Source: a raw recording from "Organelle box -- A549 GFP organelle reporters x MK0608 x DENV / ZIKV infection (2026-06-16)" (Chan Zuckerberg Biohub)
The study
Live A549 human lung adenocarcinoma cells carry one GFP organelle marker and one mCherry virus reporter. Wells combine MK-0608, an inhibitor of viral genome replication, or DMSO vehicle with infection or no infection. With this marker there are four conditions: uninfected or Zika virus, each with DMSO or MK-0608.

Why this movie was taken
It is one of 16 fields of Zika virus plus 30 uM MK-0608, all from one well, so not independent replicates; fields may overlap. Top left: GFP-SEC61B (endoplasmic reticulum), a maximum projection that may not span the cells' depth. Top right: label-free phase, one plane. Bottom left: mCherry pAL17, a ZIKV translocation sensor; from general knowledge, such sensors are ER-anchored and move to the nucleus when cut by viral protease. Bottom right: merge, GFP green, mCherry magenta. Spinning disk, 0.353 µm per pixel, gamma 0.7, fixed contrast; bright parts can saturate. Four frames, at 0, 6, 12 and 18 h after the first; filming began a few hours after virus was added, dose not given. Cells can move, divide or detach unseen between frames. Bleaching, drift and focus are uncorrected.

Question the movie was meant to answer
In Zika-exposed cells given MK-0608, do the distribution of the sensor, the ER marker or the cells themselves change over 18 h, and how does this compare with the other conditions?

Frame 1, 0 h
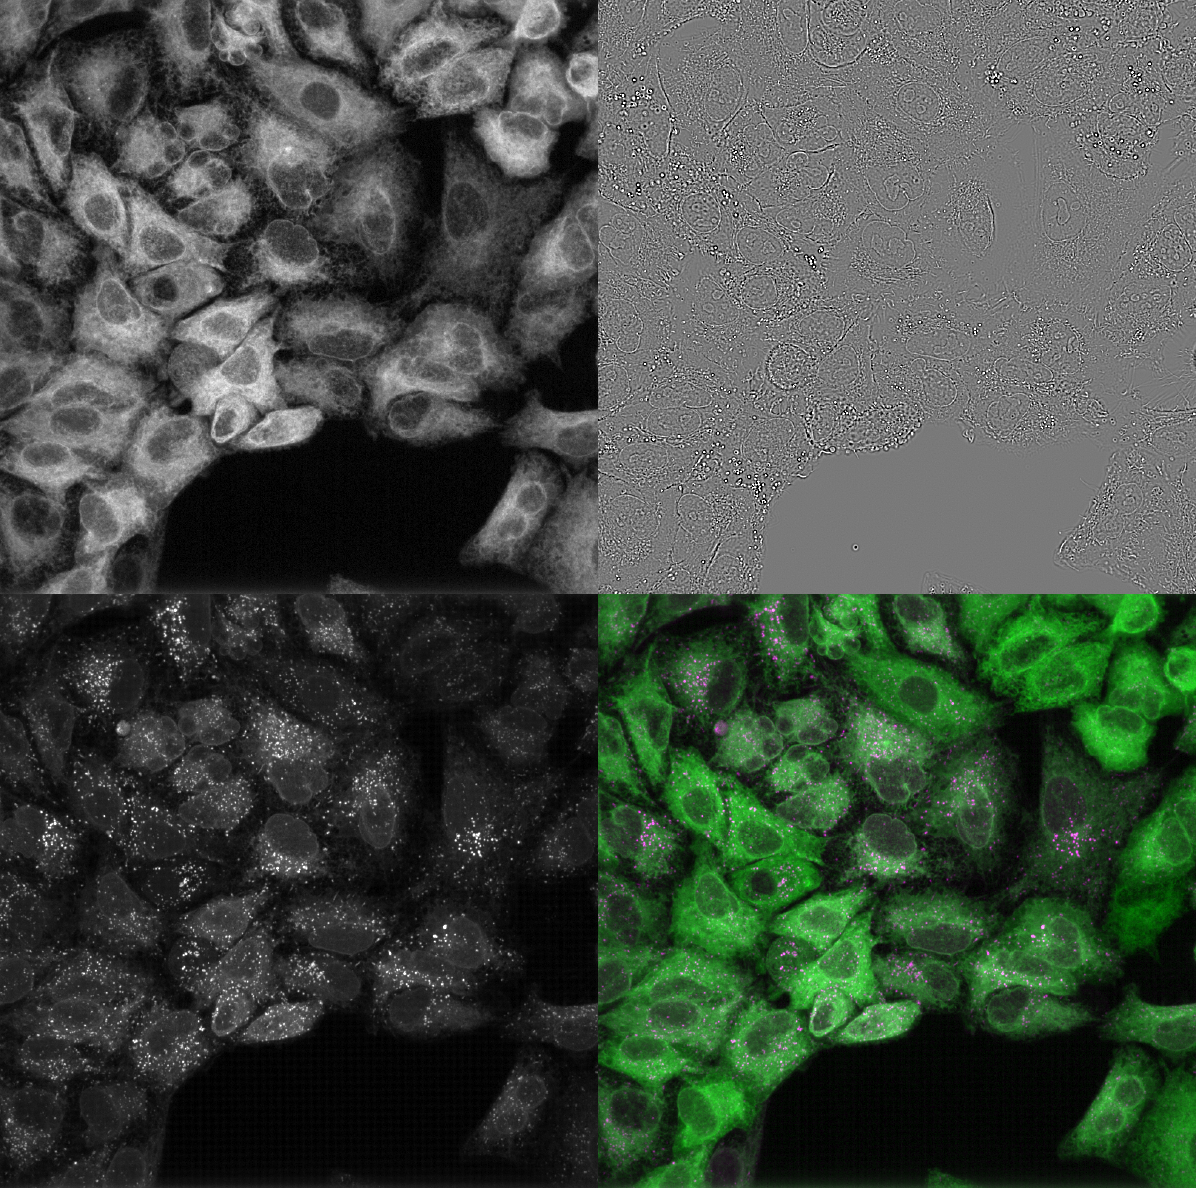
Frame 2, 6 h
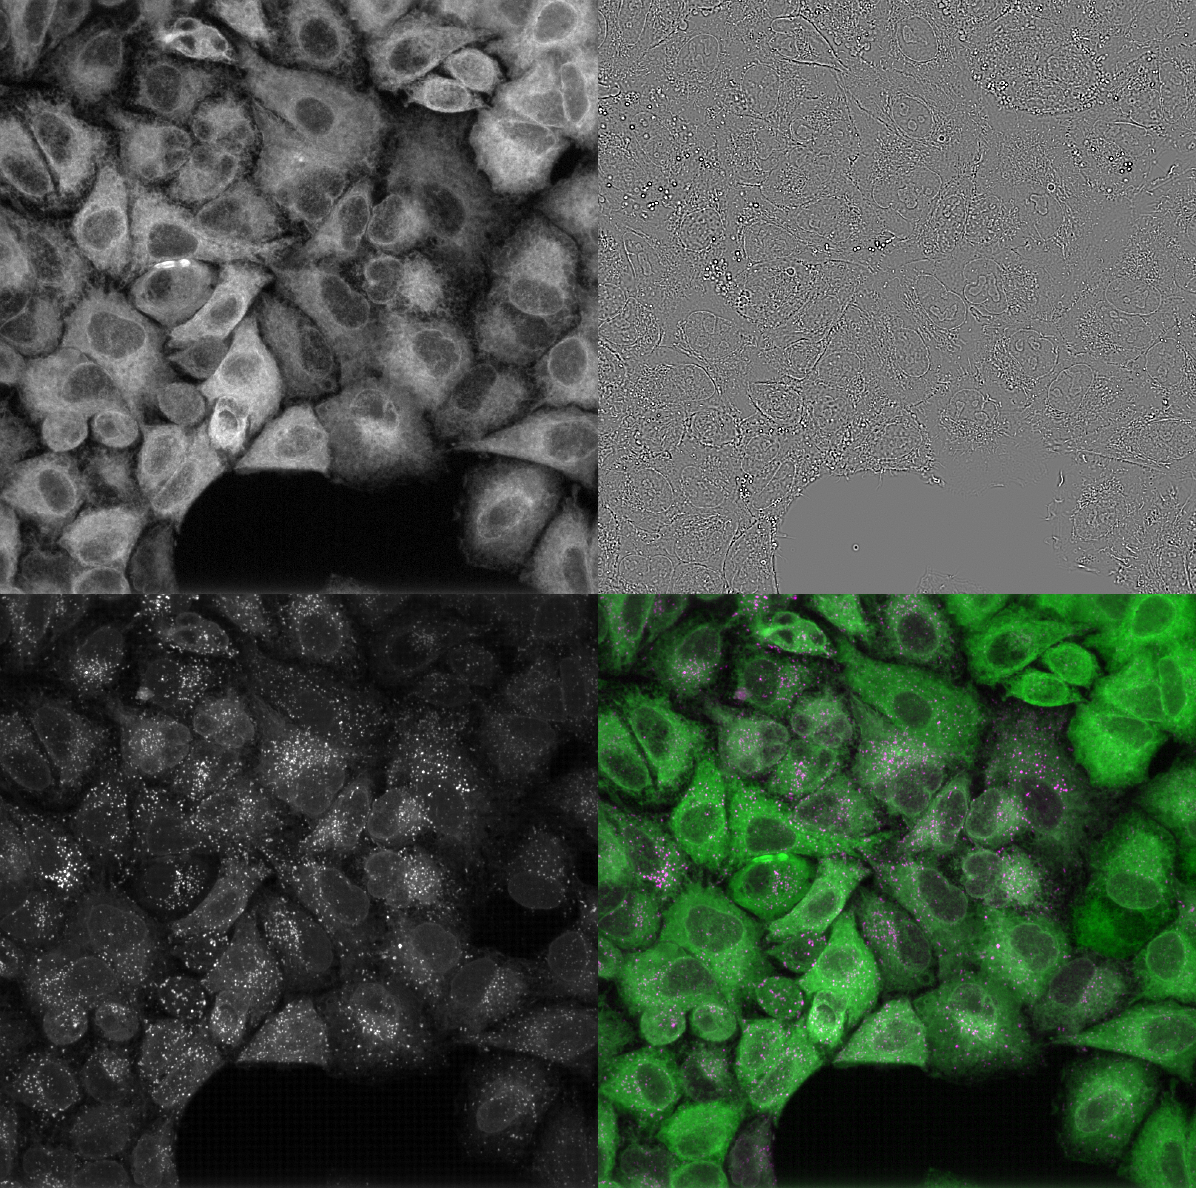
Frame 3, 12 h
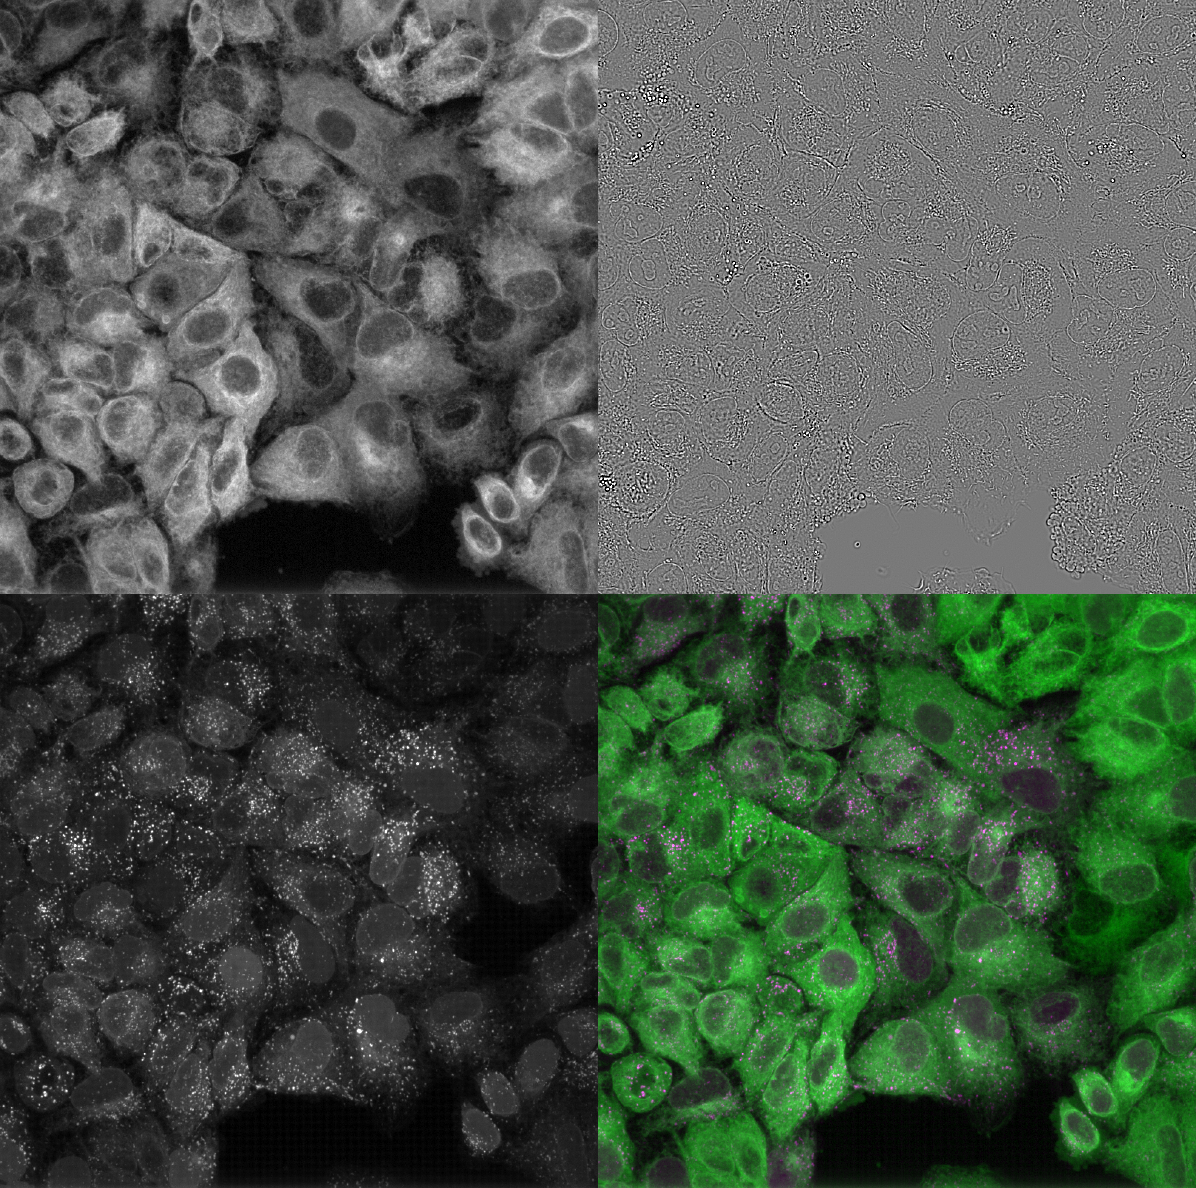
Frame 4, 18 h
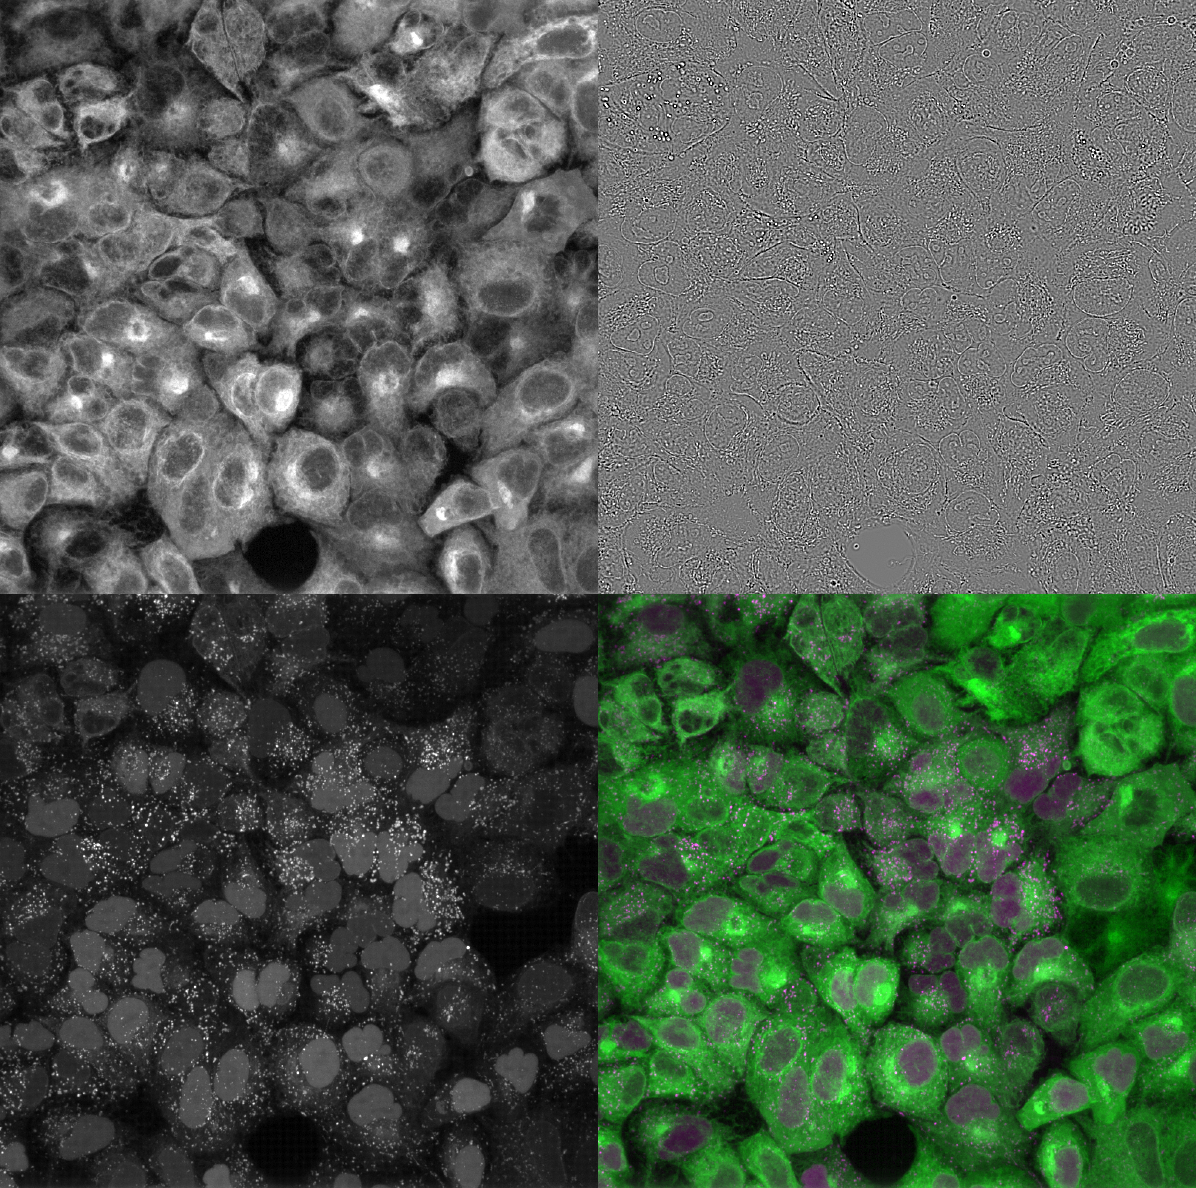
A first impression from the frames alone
Under polymerase inhibition, sensor cleavage appears before bulk ER condensation. At 12 h about six nuclei hold freed mCherry while SEC61B masses are no commoner than at 0 h. By 18 h masses have risen about fourfold. In vehicle fields ER masses had already at least doubled at 6 h, when only a few nuclei were filled. One reading is that low protease from limited translation suffices to cut the sensor, while ER condensation needs the RNA copying or viral protein load that the drug restrains (inference). Accumulation of nuclear mCherry and different detection limits could give the same order.

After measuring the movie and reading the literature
Drugged Zika infection: sensor before ER clumping unproven
In one Zika-exposed well given a polymerase inhibitor, nuclei filled with the protease sensor about 6 h later than in one untreated well and endoplasmic reticulum (ER) clumps stayed fewer, but six-hour frames do not show that the sensor acts before the ER clumps in any cell.

The decisive test, following single cells at short intervals through both changes, cannot be run on four frames six hours apart. The test I could run, whether ER masses are rarer around filled nuclei under the drug once background is allowed for, gave little support to a changed order.

What is seen: in the main field filled nuclei go 0, 0, 5, 43 and ER masses 7, 4, 8, 33. The description therefore holds there, and in D4_11, but not in D4_9, where ER masses triple by 12 h: 2 of 3 drug fields. Both vehicle fields have raised ER masses at 6 h (29 and 34) with 11 and 8 filled nuclei. The uninfected, drug-treated field shows neither change. Drug fields at 12 and 18 h resemble vehicle at 6 and 12 h in filled nuclei, but have fewer ER masses. This gap, in one well per arm, is the main evidence for the first reader's idea.

Cell by cell it weakens. In D4_9, four of four adjacent cells show neither change at 6 h and both at 12 h (identity tentative). In all, 9 of 27 filled nuclei at drug 12 h and 14 of 23 at vehicle 6 h have an ER mass nearby. Rings of the same shape at random places are positive 12% and 38% of the time, so the excess is similar in the two arms. The drug stays lower among the most weakly filled nuclei (3/14 v 7/11; 17/44 v 9/11), not above threefold contrast. In main, all three ER-positive nuclei at 12 h are small, and compact cells have compact ER anyway; the brightest early nucleus has no mass. Filled nuclei without a detected mass occur in vehicle too.

Projection, gamma and thresholds could shape the result. A maximum projection can brighten thick or rounded cells and overlay ER on a nucleus; main's filled count at 12 h is 23 or 4 depending on cutoff; display grey levels change the size of the per-cell gap. They are unlikely to create the infection-dependent changes, absent from the uninfected field.

I favour a delayed programme read by two signals with different build-up and detection limits. That cause is untested. The nearest paper I opened, PMC9640912, shows a protease reporter and perinuclear ER rising together in dengue infection; PMC10754076 shows ZIKV proteins without the polymerase clustering ER. What is left as new is only the delay of both readouts under this drug, in three fields of one well.

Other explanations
1. Real dissociation, ER condensation needing more viral load than sensor cutting (about 15%). For: fewer ER masses at similar filled counts, in 3 of 3 drug fields. Against: background-adjusted per-cell difference is small and absent above 3x nuclear contrast; D4_9 quartet; 6 h sampling. If real, RNA copying itself is unlikely to be what is needed, since ZIKV NS1-4B expression clusters ER (PMC10754076).
2. Well, crowding or virus-exposure differences (about 15%). For: one well per arm and more crowded drug fields at 18 h. Against: B4_6 shows neither signal, but this tests drug alone, not well effects.
3. Measurement (about 5%): thresholds or neighbours' masses entering the ring. For: random-ring rate 0.12 v 0.38, and main's three ER-positive nuclei at 12 h are all small (0 of 2 non-edge nuclei above 700 px were positive). Against: counts keep direction across cutoffs and clear examples are visible.

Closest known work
Nearest opened: PMC9640912 (parts read). DENV in U2OS, protease-released nuclear reporter plus ER marker; translocation from about 8 h, 50% at about 14 h; perinuclear ER intensity correlates with nuclear reporter. Same pairing; differs in virus, cells, no polymerase inhibitor, order not stated in what I read.
PMC10754076 (passages read): ZIKV gathers ER into perinuclear compartments; NS1-5 or NS1-4B expression suffices. No protease sensor or nucleoside drug in passages read.
PMC4862633 (passages read): 7DMA (the same compound as MK-0608, established knowledge) inhibits ZIKV in Vero; RNA production begins 10-12 h. No sensor or ER imaging in passages read.
PMC11915877 (passages read): JEV NS1 concentrates ER.
Abstracts only: PMC7708840, ZIKV dense central ER; PMC6508626, DENV organelle formation uncoupled from RNA replication.
Left as new: only the descriptive delay of both readouts under the drug in this well.

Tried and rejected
My first reading, that drug lowers ER masses around filled nuclei at matched fill (9/27 v 14/23; ER score p = 0.008; 71/127 v 75/93), was dropped as evidence for dissociation after the random-ring control: random rate 0.12 v 0.38 early and 0.42 v 0.68 late. The a check display-independent p values treat cells of one well as independent. On display grey levels the early raw gap is larger (8/24 v 17/23, p = 0.008; random 0.15 v 0.47), so gamma and cutoff alter its size. The random rate itself contains ER masses of infected cells, so subtraction is conservative.
Hand-placed nuclei with a wide annulus: denominator set by thin cell edges; Spearman N/C-ER 0.30-0.52 not relied on.
Opened-image ER area: did not separate conditions at 0 h. mCherry/GFP ratio: biased by dim cells.
Tracking: only a few cells, identity tentative. Drift, focus and bleaching not corrected; mean GFP and mCherry do not fall in drug fields.

